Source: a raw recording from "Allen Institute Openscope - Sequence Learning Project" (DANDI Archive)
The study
Head-fixed mice on a running wheel passively watch three 2 s greyscale natural movie clips (A, B, C) while two-photon microscopy images four visual cortical areas at two depths each. Sessions in random order come before and after training sessions, in which A-B-C repeats for 50 minutes, then 20 minutes of random order. The study asks whether cortical neurons come to predict a learned sequence.

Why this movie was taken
It is one of many recordings, not chosen for what it shows. Awake female mouse 686385, 161 days old, Cux2-CreERT2;Camk2a-tTA;Ai93; one earlier training session on record. Anteromedial visual cortex (AM), 175 µm deep, 1 min into the session, repeats 12-22 of 500. GCaMP6f in upper-layer excitatory neurons brightens when a cell fires. Left: fluorescence, fixed contrast. Right: same field as dF/F against each pixel's median in this clip, 0% black to +112% white; slow or constant signal is therefore hidden. Flickering speckle is noise. 142 frames, 0 to 59.25 s, about 0.42 s apart, each averaging 4 raw frames, so brief events are blurred; smoothed, motion-corrected by the authors. Pixels 1.17 µm. Clips run back to back: A starts at 4.8 s and every 6 s after, B 2 s and C 4 s later. Mean running speed per 3 s varies from 0 to 51 cm/s.

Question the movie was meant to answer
Which cells change in brightness, when, and does this bear any relation to the clips or to running?

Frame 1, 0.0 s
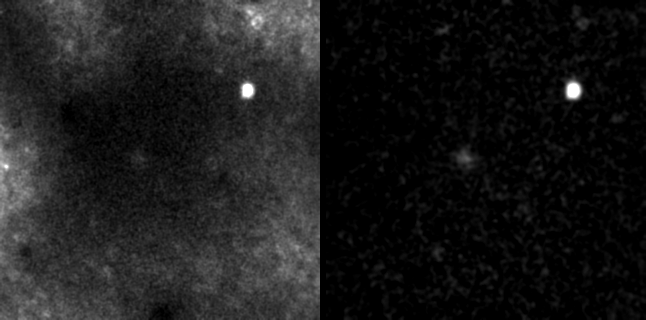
The tissue is layer 2/3 of mouse area AM, a higher visual area, where excitatory pyramidal neurons combine visual input with local recurrent, feedback and running-related signals. When one of these neurons spikes, calcium enters through voltage-gated channels, binds GCaMP6f and brightens the cell. The calcium is then pumped out and the signal decays over several hundred milliseconds, so sustained brightness implies repeated firing. In other work, neurons at this depth fire sparsely, and running shifts their activity in either direction, with a net decrease in AM (PMC8967903). Here A-B-C repeats, so the test is whether any cell fires at a fixed point in the cycle, follows running, or does neither.

At this moment, 1.2 s into clip A, activity is very sparse. One compact, soma-sized neuron is far above its own median, saturating the dF/F scale, so it has probably just fired a burst or is still firing. A second, weaker source has soft edges, suggesting a cell out of focus or active neuropil, and a third is only just raised. The rest of the population is near baseline; the uneven haze is resting neuropil fluorescence, with dark gaps that are probably vessels. One frame cannot separate a clip response from spontaneous or running-related firing.

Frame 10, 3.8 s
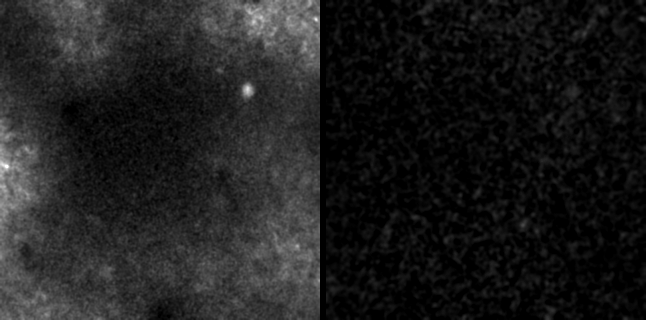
The bright neuron's burst is ending and its calcium is being cleared. Its signal drops steeply by 0.8 s, then declines slowly through clip B into clip C, nearing its median by 3.8 s. That tail outlasts GCaMP6f's usual decay after a few spikes, so firing probably tapered off, or strong calcium buffering in this cell slowed recovery. The cell still stands out in raw fluorescence at its median, so it may express much indicator, be tonically active or be overfilled and unhealthy.

Meanwhile two other neurons fire in sequence in the second half of clip B. One near the field's edge peaks at 2.1 s, 1.3 s into B, and as it fades a second, at the margin of the dim central region, lights up at 2.5 s, 1.7 s into B, and is nearly back to baseline by 3.4 s, consistent with short bursts. The soft source from clip A is gone by 0.8 s. Early in C, a weaker, smaller source near another edge appears and is gone by 3.8 s. The B pair could be driven one after the other by successive images, but one pass cannot exclude spontaneous firing; recurrence at the same phase is the test.

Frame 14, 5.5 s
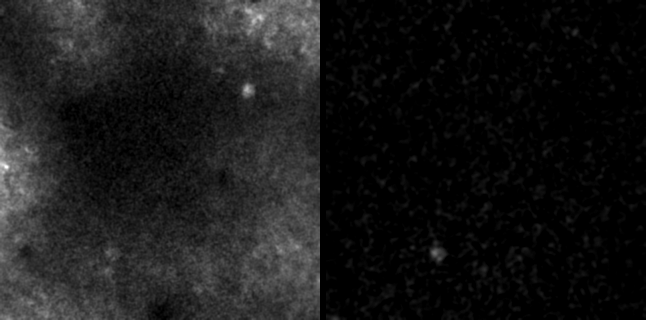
Different layer 2/3 neurons keep firing in brief turns as clip C gives way to A. Two well-separated sources brighten together at 4.2 s, about 1.4 s into C; one was already faintly up at 3.8 s. By 4.6 s both are close to baseline. Such quick recovery fits GCaMP6f clearing a small calcium load from one or a few spikes. Their coincidence could reflect shared visual drive or chance.

The switch to A at 4.8 s does not recruit the population. At 5.0 s one small source rises near the field's edge, perhaps with another cut off at a corner. It is the cell that also fired 0.6 s into C at 3.4 s, so it is unlikely to be a pure A-onset response. Both are gone by 5.5 s, when a larger, soma-sized cell becomes active 0.7 s into A. That cell was faintly up 1.2 s into the previous A, so early-A images may drive it, though this is still weak evidence.

Meanwhile the bright neuron settles at its median in raw fluorescence with no new burst, so its slow calcium recovery is now complete.

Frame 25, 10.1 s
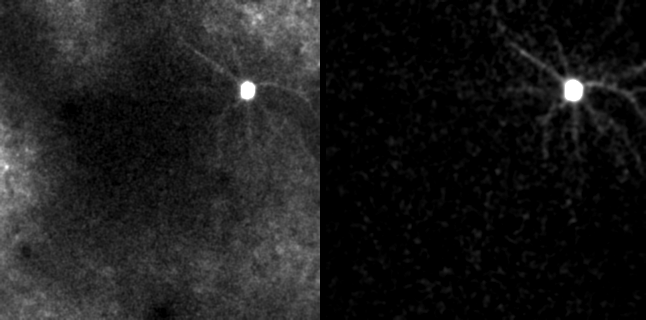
The bright neuron fires a second, strong burst midway through clip C, while the mouse is almost still (mean 2 cm/s over these 3 s). It is near its median at 9.2 s, slightly raised at 9.7 s, and by 10.1 s its soma is saturated and calcium fills radiating processes, probably basal and oblique dendrites. Spikes likely back-propagated and opened dendritic calcium channels, though local dendritic spikes could add to this. Such a responsive, intact arbor makes the earlier guess of an unhealthy cell less likely. Quiet at 6.3 s in A and silent midway through the previous C, it is not locked to one cycle phase; the drop in running from 22 cm/s is a possible influence.

Other neurons, by contrast, begin to repeat with the clips. Late in B the cell near the edge peaks at 8.4 s and its neighbour at the margin of the dim region at 8.8 s, the same two cells in the same order as in the previous B. The early-A cell peaks at 5.9 s, 1.1 s into A. Successive images probably drive each in turn, though two passes could still coincide by chance. Late in A, at 6.3 s, three cells near one corner fire together, and as the B pair fades a third source near them brightens early in C.

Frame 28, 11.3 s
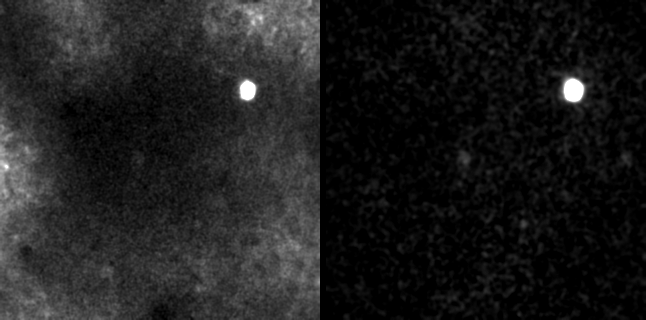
The bright neuron is clearing calcium from its dendrites faster than from its soma. The arbor stays lit through late C at 10.5 s, fades at 10.9 s and has almost vanished by 11.3 s, while the soma remains saturated. Thin dendrites have more membrane per volume, so pumps can empty them sooner once spiking slows. The larger soma holds its load longer, though continued firing is possible and clipping hides any decline there. A slight focal shift could exaggerate the dendritic loss.

This changes the phase argument: a burst begun in C can leave the soma bright into A without a visible arbor, so the first frame may have caught the tail of a similar C burst. Silence midway through the intervening C therefore argues only against firing on every cycle, not against an unreliable C preference.

The switch to A at 10.8 s again recruits no population response. By 11.3 s only a few weak, roughly soma-sized sources appear, too faint to call clip responses.

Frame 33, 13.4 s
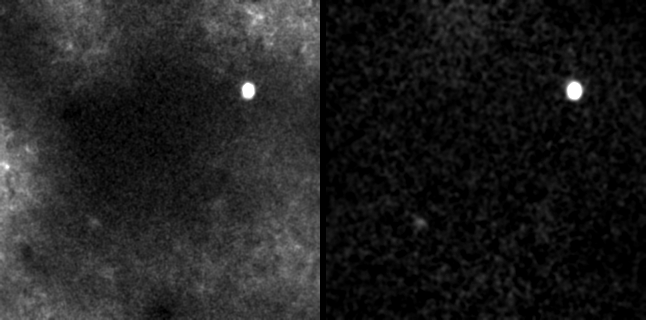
The bright neuron is slowly clearing calcium from its soma, with no sign of a new burst. It stays above the dF/F ceiling, but its saturated footprint shrinks steadily from late A into B, its glow halving about every 1.3 s, and the arbor does not relight. Recovery this slow probably reflects a very large calcium load and strong buffering, perhaps by the indicator itself, though tapering firing is not excluded.

Other neurons follow different time courses during A, and two of them fired in A before. The early-A cell brightens at 11.8 s, 1.0 s into the clip, the phase at which it fired in the previous A, so early-A images are becoming a plausible drive. The soft-edged central source from the first frame, also then in A, returns from 11.3 to 12.2 s and is gone by 13.0 s; it was not seen in the A between, so its link to the clip is looser. A small source that fired in C at 4.2 s also lasts, peaking at 12.6 s, which ties it to no one clip.

The switch to B at 12.8 s triggers no population response; by 13.4 s only one new, roughly soma-sized source stands out. Whether it prefers B needs later repeats.

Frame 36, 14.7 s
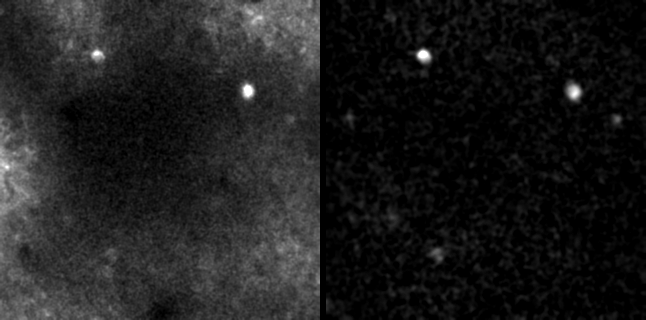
Late in clip B, the same two layer 2/3 neurons fire in the same order for the third consecutive time, which makes clip-driven activity likely. The cell near the edge peaks at 14.3 s, 1.5 s into B. Its neighbour at the margin of the dim central region is weakly raised at 14.3 s and above the dF/F ceiling by 14.7 s, 1.9 s into B, standing out in raw fluorescence too. That steep rise suggests several spikes within a few hundred milliseconds. Each cell probably prefers a different moment of the clip, so the relay follows the images, although a fixed order cannot exclude learned timing.

Other firing is less orderly. A weaker source beyond the bright neuron grows from 13.9 to 14.3 s in B, then fades; it fired earlier in C and in A. The early-A cell is also weakly raised at 14.7 s, off its usual phase, so its preference for A is strong but not absolute. The early-B source has gone by 13.9 s.

The bright neuron finally drops below the ceiling at 14.7 s, more than 4 s after its burst was seen. Its unbroken decline favours slow calcium clearance over renewed bursting.

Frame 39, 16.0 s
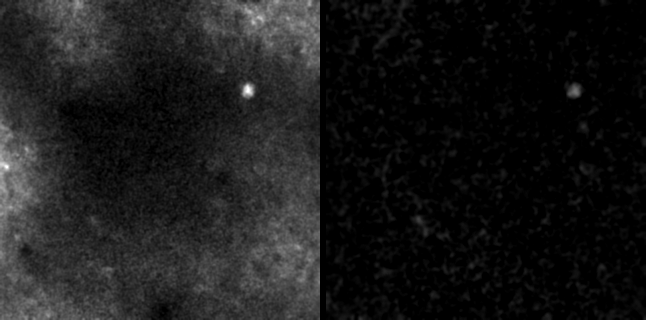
The late-B activity gives way to a short relay of other layer 2/3 neurons as clip C begins at 14.8 s. The late-B cell at the margin of the dim region falls from above the ceiling to an intermediate level by 15.1 s and is undetectable by 15.5 s, so it fired a brief burst and cleared its calcium quickly. The weaker late-B sources also fade.

By 15.1 s two cells on the opposite side of the dim region brighten. As the stronger one fades, its close neighbour rises at 15.5 s, then nearly disappears by 16.0 s. That neighbour is the cell seen 0.6 s into the B just ended, so it is not selective for C. These are separate, stationary sources, so different cells probably fired a few spikes in turn. Shared drive from early-C images is possible for the first pair, but one clear pass cannot show it.

The bright neuron keeps declining without a new burst or a relit arbor. In the same tissue, the margin cell recovered far faster, supporting an unusually large load or strong buffering in this neuron. It was bursting 1.3 s into the previous C; at 1.2 s into this one, it is not.

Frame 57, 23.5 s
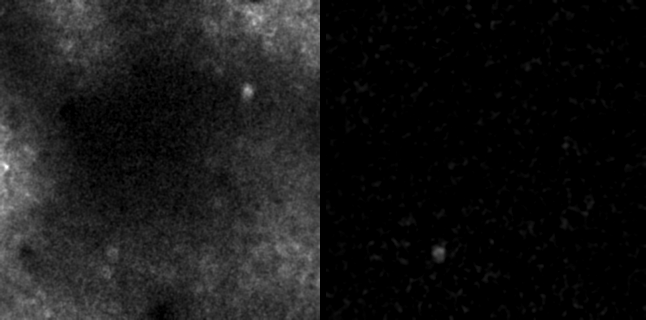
Layer 2/3 again follows the clips in a few cells while running speeds up from about 10 to 41 cm/s. The early-A cell fires at 17.6 s, 0.8 s into A. In B, the cell near the edge peaks at 20.2 s and its neighbour at the margin of the dim region at 20.6 s, 1.8 s into the clip, the fourth such pairing in four cycles. At 23.5 s, 0.7 s into the next A, the early-A cell is active once more. Repetition this regular makes image drive much likelier than chance for these three cells, and faster running does not abolish it.

Between these moments the field is nearly silent, as at 18.5 s. At the B-to-C switch other cells add activity that has no such record. One member of the corner group rises at 20.6 s, and by 21.0 s it and another, well-separated cell are at or near the dF/F ceiling, with a source at the field's edge following at 21.4 s. Signals this large probably reflect several spikes each. All are gone by 22.3 s, so these cells cleared their calcium quickly.

The bright neuron reaches its median by 18.5 s and shows no burst through this C, even though its slow tail would have betrayed one. Any C preference is unreliable.

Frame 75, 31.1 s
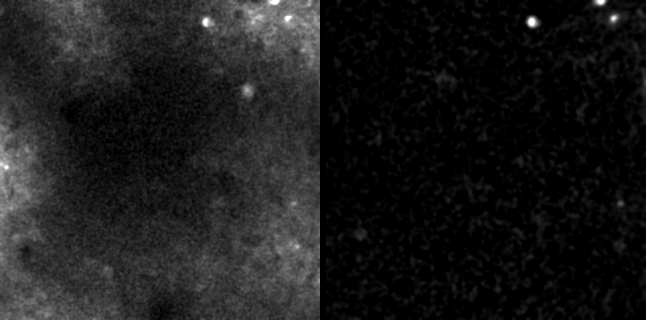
Three layer 2/3 neurons keep their places in the cycle while the mouse runs fast (33 to 51 cm/s). In B the cell near the edge peaks at 26.1 s and its neighbour at the margin of the dim region is strong at 26.5 and 26.9 s, just before C, then fades by 27.3 s. The early-A cell, off between, fires at 29.8 s, 1.0 s into A, as in each of the four A clips before. Five consistent cycles point to drive by particular images.

Other firing is sparser and less regular. A cell near one side is strongly active 0.4 to 0.8 s into B, with no comparable response in earlier B clips. A different cell is weakly active late in C at 28.6 s.

At the A-to-B switch, at 30.7 and 31.1 s, three cells clustered near one corner are bright in both raw fluorescence and dF/F, joined at 30.7 s by others farther away. The same three fired together late in A at 6.3 s but not in the A clips between. Shared input or mutual excitation probably links them, without reliable clip drive. The long-tailed bright neuron stays near its median, with no sign of a burst in another C.

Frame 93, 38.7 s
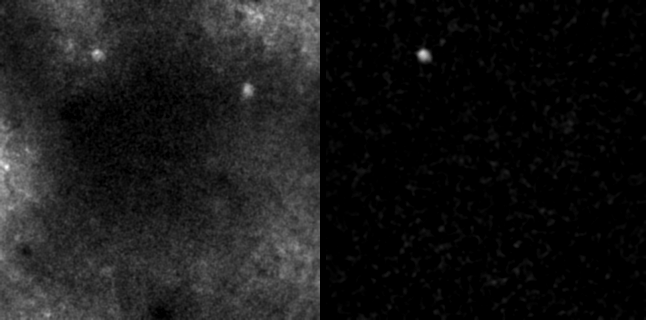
The B pair and the early-A neuron continue cycle after cycle, so image drive remains the best explanation. The cell near the edge is active at 31.9 to 32.4 s and 37.8 to 38.2 s, about 1.1 to 1.6 s into B. Its neighbour at the margin of the dim region follows, peaking at 32.8 s and at 38.7 s, the sixth and seventh consecutive B clips in which it has fired as the clip ends. The early-A cell is strong at 35.7 s, 0.9 s into A. The mouse runs steadily at 43 to 51 cm/s, so their timing survives sustained running.

A neuron beside the long-tailed one argues against a general rule: it fires 0.8 s into C at 33.6 s, then 0.6 to 1.0 s into B at 37.4 to 37.8 s, so it is not locked to one phase. Another cell, active at 37.4 s, also fired 0.4 s into B at 25.2 s, but at the end of A at 30.7 s, so any early-B preference is loose.

The three corner cells are off by 32.4 s and do not return at 37.4 s, which weakens B onset as a reliable drive. The long-tailed neuron stays near its median.

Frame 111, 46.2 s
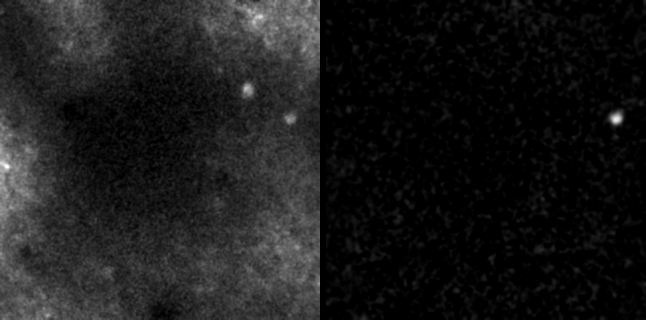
The late-B neuron at the margin of the dim central region fires at the B-to-C switch for the eighth consecutive cycle. It is silent in mid-B at 43.7 s and strongly active at 44.5 and 45.0 s, after the cell near the edge peaks at 44.1 s. The early-A cell keeps its place too, at 41.6 and 42.0 s. Late-B images are the likely drive of the first cell; anticipation of C cannot be separated from them in a fixed order.

It does not fire alone: three cells clustered near a different corner from the earlier trio light up at 45.0 s, 0.2 s into C. Two of them fired together at the same phase, 0.3 s into C, at 15.1 s, so early-C images may drive them weakly, since they were not both seen in the C clips between. The third had fired in early B and late in A. All are off by 46.2 s, fitting brief bursts.

The neuron beside the long-tailed one is then strongly active 1.4 s into C, the same cell that fired at 33.6 s in C and 37.4 s in B. The long-tailed neuron stays at its median while the mouse keeps running.

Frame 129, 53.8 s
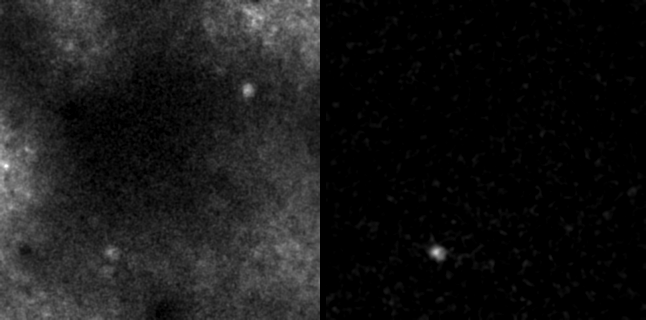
The three clip-following neurons hold their timing as the mouse slows to about 20 to 25 cm/s. The early-A cell is active at 47.5 and 47.9 s, 0.7 to 1.1 s into A, and again at 53.8 s, 1.0 s into the next A. It is the cell seen at this phase in each earlier A, so early-A images are its probable drive.

In B, the cell near the edge peaks at 50.4 s and the late-B neuron is active at 50.4 s and stronger at 50.8 s, just as C begins, its ninth consecutive response. It is dark by 51.3 s, so this burst was brief and its calcium was cleared within about half a second. At 51.3 to 52.1 s, early in C, a source cut off by the field edge is strongly active. It is one of the three corner cells that fired together at 6.3 and 31.1 s, now without its partners, so their link is not obligatory.

The cell beside the long-tailed neuron clears by 47.5 s, and only weak sources appear late in A and C. The long-tailed neuron shows no burst.

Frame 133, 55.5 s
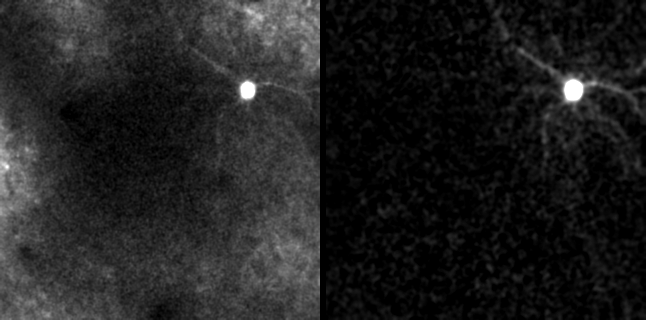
The long-tailed neuron fires another strong burst, its first since about 10 s, and calcium again fills its dendrites. It sits at its median at 54.6 s, its soma is clearly raised at 55.0 s, 0.2 s into B, with branches already faintly lit, and by 55.5 s the soma is saturated and several branches are bright. The steep climb over successive frames suggests a spike train rather than one brief volley, probably with back-propagating spikes opening dendritic calcium channels.

The earlier burst was under way in mid-C and this one starts around the A-to-B switch, with many quiet cycles between, so a C preference now looks unlikely. Running fits better: the mouse was almost still at the 10 s burst, the cell was silent through more than 30 s of running at 20 to 51 cm/s, and speed has now fallen to a mean of 14 cm/s. Running, or the arousal that goes with it, may suppress this cell, as in many AM neurons (PMC8967903), though few bursts support this. Faint background signal also rises across the field, which could be neuropil activity, but slight tissue movement could produce it.

Meanwhile the early-A neuron is faint by 54.2 s and gone by 54.6 s, consistent with a brief burst.

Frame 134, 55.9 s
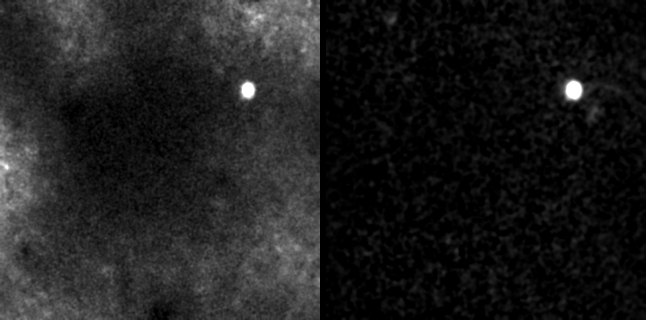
The long-tailed neuron has passed the peak of its burst and is clearing calcium from its dendrites first. Most branches lit at 55.5 s are back at background 0.4 s later, 1.1 s into B, and only a faint stretch of one long branch remains. The soma stays above the dF/F ceiling with a clearly smaller saturated footprint. This repeats the order seen after the 10 s burst, supporting faster extrusion from thin, high-surface dendrites. This time the arbor goes dark sooner, probably because the strongest firing was shorter, although a small focal shift could also hide thin branches. Clipping hides whether the soma is still firing weakly.

A weak, soft-edged source appears just beside this neuron, off the lit branches. It could be a neighbouring cell firing a few spikes or local neuropil, but is too faint to call a B response. The cell near the field edge that leads the B relay in every cycle is also rising, at its usual phase. No wider population joins the burst.

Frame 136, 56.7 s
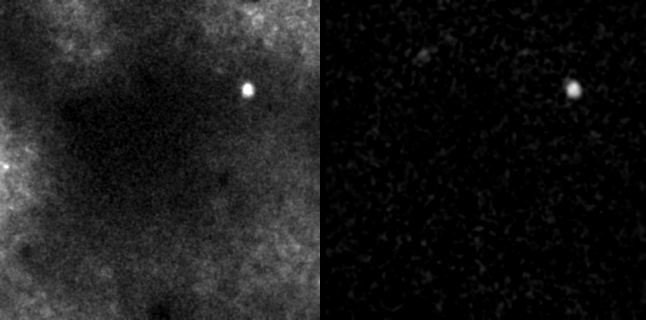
The long-tailed neuron's burst has subsided and it is clearing calcium from its soma faster than after its 10 s burst. The last lit stretch of dendrite is gone by 56.3 s, the saturated somatic footprint shrinks, and by 56.7 s the soma is below the dF/F ceiling, about 1.2 s after the arbor lit up. Its glow halves about every 0.5 s, against about 1.3 s in the earlier recovery. The same cell recovering at such different rates suggests that load size or continued firing set the long tail, so my emphasis on strong buffering as a fixed property of this cell now looks too strong.

The soft source beside it is gone by 56.3 s, as expected for weak, brief activity. The B relay runs again, but weakly. The cell near the field edge is up at 56.3 s and fades by 56.7 s, when the late-B neuron at the margin of the dim region is faintly active 1.9 s into B, its usual phase. This is its tenth consecutive response and by far its smallest, so its timing is kept while its gain varies.

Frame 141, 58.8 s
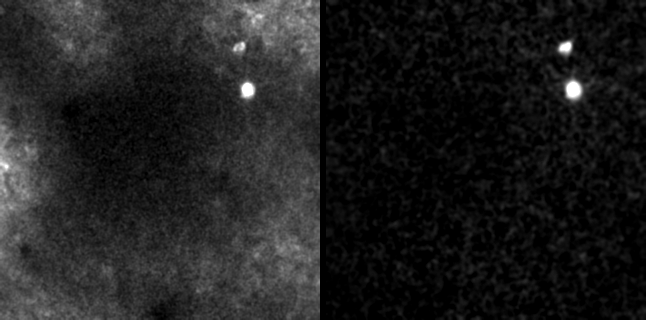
Two neurons fire through clip C and then brighten together at the C-to-A switch, now that the mouse has stopped (mean 0 cm/s). A ring-shaped neighbour of the long-tailed neuron is weakly active at 57.1 s, 0.3 s into C, above the dF/F ceiling at 57.6 and 58.0 s, and partly recovered by 58.4 s, as expected after several spikes. The ring fits indicator excluded from the nucleus. This cell has not fired clearly before: the one active in C at 33.6 and 46.2 s is a different neighbour, so nine earlier C clips passed without a response and C alone does not drive it.

The long-tailed neuron rises slightly at 57.1 s, declines until 58.4 s, then saturates again at 58.8 s with its branches beginning to light. It therefore fires repeatedly over these few seconds.

Both cells jump at 58.8 s, just as A begins, so firing may have started late in C rather than in response to A. Shared recurrent input, or the change of state as running stops, could drive both. The background also lifts slightly, so a small focal shift may add to the jump, but is unlikely to explain such a large somatic rise.

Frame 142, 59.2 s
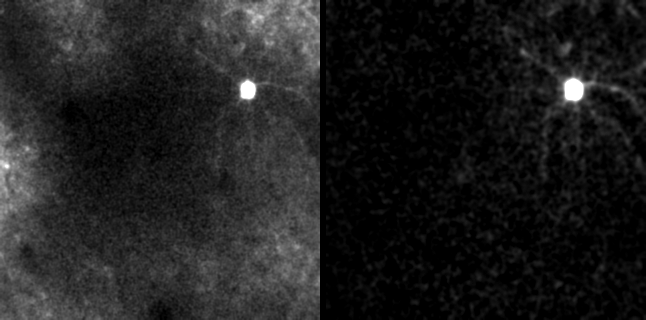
The long-tailed neuron escalates into its third arbor-filling burst while its ring-shaped neighbour shuts down. The neuron's saturated soma enlarges, and the branches that were faint at 58.8 s now fill with calcium about 0.4 s into A, brightest along one long, curved branch. A strengthening spike train, with back-propagating spikes opening dendritic calcium channels, probably explains why soma and arbor brighten together, though a small focal shift could add to the branches' visibility. The neighbour falls from above the dF/F ceiling to a faint trace in one frame, so it has probably stopped firing, and any input the two shared did not hold them together.

Arbor-filling bursts have now been seen in mid-C, early B and early A, which argues against locking to any one clip. They came when the mouse was almost still (2 cm/s), slowing (14 cm/s) and stopped, and none came in some 36 s of steady running, so suppression by running or its associated arousal is the better account. With so few bursts, a slow drift in excitability remains possible. The early-A neuron's preferred moment has not yet come when the movie ends.

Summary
Layer 2/3 excitatory neurons in AM fire sparsely, and each burst admits calcium that brightens GCaMP6f until it is cleared. No clip switch recruited the population, but three neurons followed the clips. Two fired one after the other in all ten B clips: a cell near the field edge about 0.9 to 1.6 s into B, then a neighbour as B gave way to C. A third fired about 0.7 to 1.1 s into all nine A clips shown from their start. Most other cells fired in brief, irregular turns. One neuron followed no clip. It was already bright at 0.0 s, and strong bursts filled its dendrites at 10.1, 55.5 and 59.2 s, probably through back-propagating spikes, with no burst between about 18 and 54 s, while the mouse ran. After 10.1 s its soma stayed above the dF/F ceiling for over 4 s; after 55.5 s for about 1.2 s, so calcium load or continued firing probably set the tail.

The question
Yes for a few cells. The late-B cell peaked at 2.5, 8.8, 14.7, 20.6, 26.5, 32.8, 38.7, 45.0, 50.8 and, weakly, 56.7 s. The edge cell came about 0.4 s before it. The early-A cell peaked at 5.9, 11.8, 17.6, 24.0, 29.8, 35.7, 41.6, 47.9 and 53.8 s. Shifting the cycles at random never gave such consistency, so these three of roughly 35 active cells are clip-related. Their timing held from near rest to 51 cm/s. The fixed order here cannot separate images from learned prediction, but another recording of this field helps: with clips and grey in random order six days later, apparently the same late-B cell fired at the end of all seven B clips, whether C, B or grey followed, and the early-A cell in all five A clips shown for their full 2 s. So neither needs the sequence. Running relates to the bursting neuron: its signal falls with speed (correlation -0.72 over 3 s bins). The random-order recording agrees (-0.61), but in an earlier session with the mouse still throughout it burst only now and then. Rest may permit its bursts without triggering them, and slow drift is not excluded.

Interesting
1. The clip cells keep their timing but vary in strength. The late-B cell was several times weaker at 56.7 s than usual, and in the earlier session, with the mouse still, it responded clearly in only about four of ten B clips. Arousal, adaptation or training could set the gain. In V1, movie responses are likewise precise in time and unstable in gain across weeks (PMC8397750). I am confident of the timing, less of the cause; response size across all 500 repeats against pupil and running would test it.

2. The bursting neuron seems suppressed by running. In AM, running goes with lower activity on average (PMC8967903). Confidence is moderate, as bursts are few; aligning bursts to many run starts and stops would test it. Largely the same branches lit in all three bursts, in different clips, which favours global back-propagation over input-specific dendritic spikes, and dendrites dimmed before the soma after 10.1 and 55.5 s. Faster, unclipped imaging with a structural marker would separate faster extrusion from focal shift.

3. Three neighbouring cells near one corner fired together at 6.3 and 31.1 s, but singly at 21.0 and 51.3 s. They could share input or connections. Confidence is low with two joint events; correlations over the full session, with clip and running effects removed, would test this.

